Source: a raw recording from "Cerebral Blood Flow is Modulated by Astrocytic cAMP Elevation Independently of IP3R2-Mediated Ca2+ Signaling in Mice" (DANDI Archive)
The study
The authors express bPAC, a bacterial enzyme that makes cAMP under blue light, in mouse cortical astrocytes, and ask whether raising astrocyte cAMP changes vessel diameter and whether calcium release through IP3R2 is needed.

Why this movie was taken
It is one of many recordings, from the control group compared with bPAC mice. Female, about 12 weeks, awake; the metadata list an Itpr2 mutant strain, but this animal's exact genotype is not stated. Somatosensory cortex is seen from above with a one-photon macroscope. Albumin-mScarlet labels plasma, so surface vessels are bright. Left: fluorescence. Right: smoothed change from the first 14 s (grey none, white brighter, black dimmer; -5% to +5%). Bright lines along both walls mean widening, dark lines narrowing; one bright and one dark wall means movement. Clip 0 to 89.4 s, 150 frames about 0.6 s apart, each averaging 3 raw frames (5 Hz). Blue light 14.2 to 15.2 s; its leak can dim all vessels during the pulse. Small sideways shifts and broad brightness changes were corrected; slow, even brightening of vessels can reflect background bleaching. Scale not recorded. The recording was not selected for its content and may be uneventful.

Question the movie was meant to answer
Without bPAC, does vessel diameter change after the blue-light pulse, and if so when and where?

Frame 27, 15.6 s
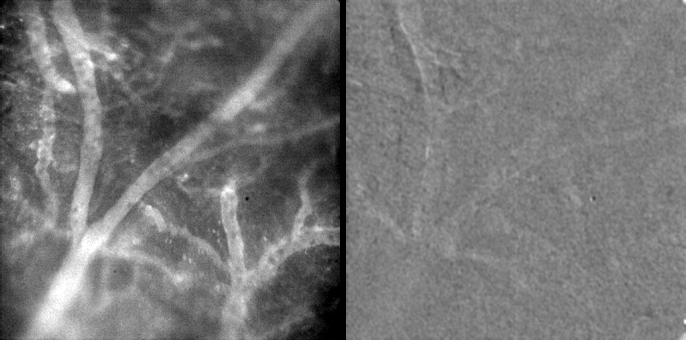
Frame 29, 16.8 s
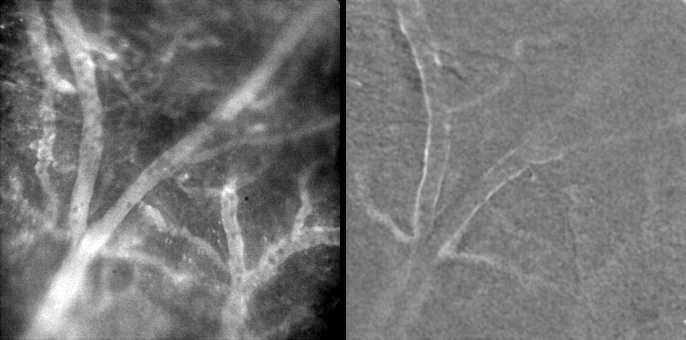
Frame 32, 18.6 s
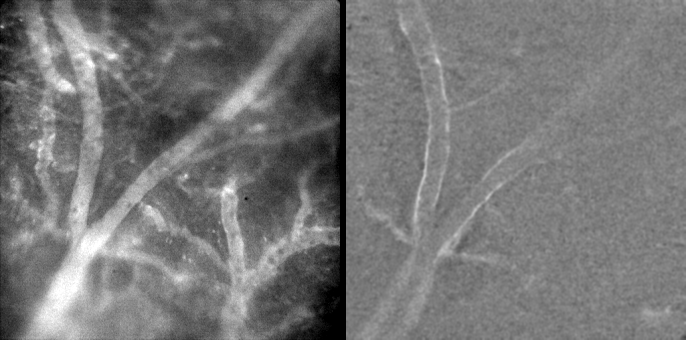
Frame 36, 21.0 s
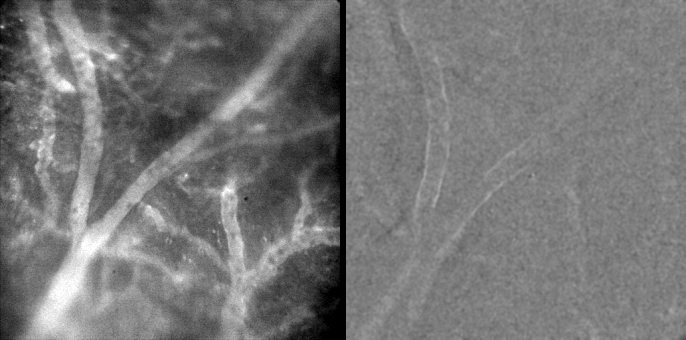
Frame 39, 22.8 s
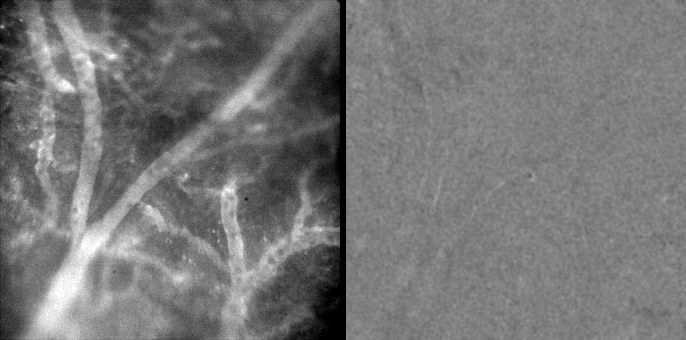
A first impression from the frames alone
Large transient widening of one vessel fork after blue light in a mouse without bPAC. Frames show paired bright lines on both walls from about 16.2 to 16.8 s. Earlier measurements give a peak near 17.4 s (about 14 to 16% in the upright trunk) and return by about 25 s, against 2 to 3% drift before the light. Astrocyte cAMP should not rise here. In published work on anesthetized mice, blue light alone dilates arterioles. Arousal, a direct light effect on the wall, or spontaneous dilation could explain it. A small brain shift at 15.0 s makes a startle plausible. It matters because bPAC recordings could carry the same component.

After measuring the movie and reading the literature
Blue light widens arteries even without bPAC
In this awake control mouse a brain-surface artery widened by about 15% for several seconds after a one-second blue flash, as in 3 of the 5 control recordings examined; a very similar experiment had already published this, and the same mouse also shows such widenings with no flash.

The cause is untested: I had no behavioural record, no no-light, red-light or shielded-eye trials, and could not read the dataset's paper. What follows separates the event, which is seen, from its mechanism, which is inferred.

The vessel fork really does widen. In the upright trunk the lumen is steady until the blue pulse ends, grows from about 16 s to a peak of 15.6% at 17.4 s, stays near 10% to 20 s and returns to baseline by about 26 s. Both walls move outward, the lower diagonal branch gains about 9% and the shared stem 4-5%. A neighbouring vessel, probably a vein, does not change. With sites placed automatically on the pre-light image, 29 of 102 widen by more than 5%, against at most 1% of sites at any off-light time. Light leak, focus, saturation, repeated frames, averaging and motion do not explain it: local displacement stays below 0.3 px while the walls move 0.9-1.7 px. The suggested startle jolt at 15.0 s was not confirmed.

A light-locked dilation appears in 3 of 5 control recordings, from 2 of 3 control mice: 381, 371 (26 of 110 sites) and 382 (10 of 59). It is absent in 2 of 5: 383 (0 of 86) and 387 (1 of 125). In 371 it has begun by 15.0 s, earlier than in 381, and in 382 the early frames include sideways movement. Two measurements count against a light-specific effect: the same mouse makes larger events with no light, at 64.8 s in 383 and 78.6 s in 382. In the one bPAC movie, a hand-chosen artery stays dilated by about 10-23%, but my automatic test missed this, so I draw no group comparison.

The best reading is startle or arousal hyperaemia after the awake mouse sees the flash (about 62%). Brief whisking or movement gives arterial dilations that peak within seconds. Direct photodilation is the main rival (about 25%), since blue light relaxes arteriolar muscle in opsin-free anaesthetised mice. Coincidence (about 10%) remains possible for this movie.

The phenomenon is in print. PMC10487464, which I opened, used the same plasma label, thinned skull and a macroscope, found 17.9 +/- 1.2% maximum dilation in awake controls after blue LED light, proposed visual sensing and startle, and could not exclude direct light action. Only the shorter pulse and bPAC control setting differ. The dataset's record lists controls and startle as comparisons, so the confound was probably considered. The practical point, already known, is that the first ten seconds of awake recordings of this kind can contain a component that does not need bPAC.

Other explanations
(1) Direct light relaxation of arterial muscle, alone or as a contributor, about 25%. For: published in opsin-free mice, arterioles and not veins; the quick onset in 371 fits. Against: shown under ketamine-xylazine with focal fibre light; 383 and 387 do not respond, though vessel type, tone and dose may differ. Light dose here is not known to me. (2) Chance coincidence with spontaneous movement- or arousal-linked dilation, about 10% for this movie. For: two larger off-light events in the same mouse, in 2 of its 3 recordings. Against: 3 of 5 controls have an event within about 2 s of the pulse, and off-light windows rarely match it (0, 0 and 4.5%). The recordings are few and not independent, and clips have no no-light trials. (3) Imaging artefact (light leak, motion, focus, averaging), about 2%: leak ends at 15.2 s; displacement and focus changes are too small. (4) Leaky or unintended bPAC, below 1%: the single bPAC movie has a sustained time course.

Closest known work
Nearest: PMC10487464 (opened): awake mice, Alb-mScarlet, thinned skull, macroscope, blue LED about 3 mW for 3 s; control C57BL/6 arterioles reach a maximum of 17.9 +/- 1.2% in 0-10 s (14 arterioles, 5 mice), attributed to visual sensing and startle, direct light not excluded. Same sign, size, duration and confound. Differs: 3 s pulse, optogenetic Gq study instead of bPAC, 9-cis-retinal given, mean of maxima. What is left as new here is only a shorter 1 s pulse and the bPAC control setting. PMC5290324 (opened): blue light dilates arterioles, not veins, in opsin-free mice; anaesthetised, fibre light. PMC8802326 (opened): whisking, twitches and arousal cause arterial dilation peaking within seconds; sleep also gives dilations above 10%. PMC4686123 (not opened, abstract): optogenetic light activates the retina and causes behavioural artefacts.

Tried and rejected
A first script failed on an import. The whole-panel percentile index was too mixed to rank events, so I measured widths. The first cross-movie widths used vessels chosen by eye, partly for responsiveness; the five-movie mean (peak 8.7% at 18.0 s) is descriptive only. I repeated the comparison with automatically placed sites, chosen and quality-filtered on the pre-light image alone. It agrees for controls and finds the visible off-light events in 383 and 382, but misses the visible sustained dilation in the bPAC movie, so it cannot be used for bPAC against control. The first 8 s of each clip are not scored. In 382 the 'wide' vein, and segments in 387 and 363, have overlapping or low-contrast walls and were used only qualitatively. Light leak, registration, focus and bleaching were rejected as causes. A startle shift at 15.0 s in 381 could not be established.

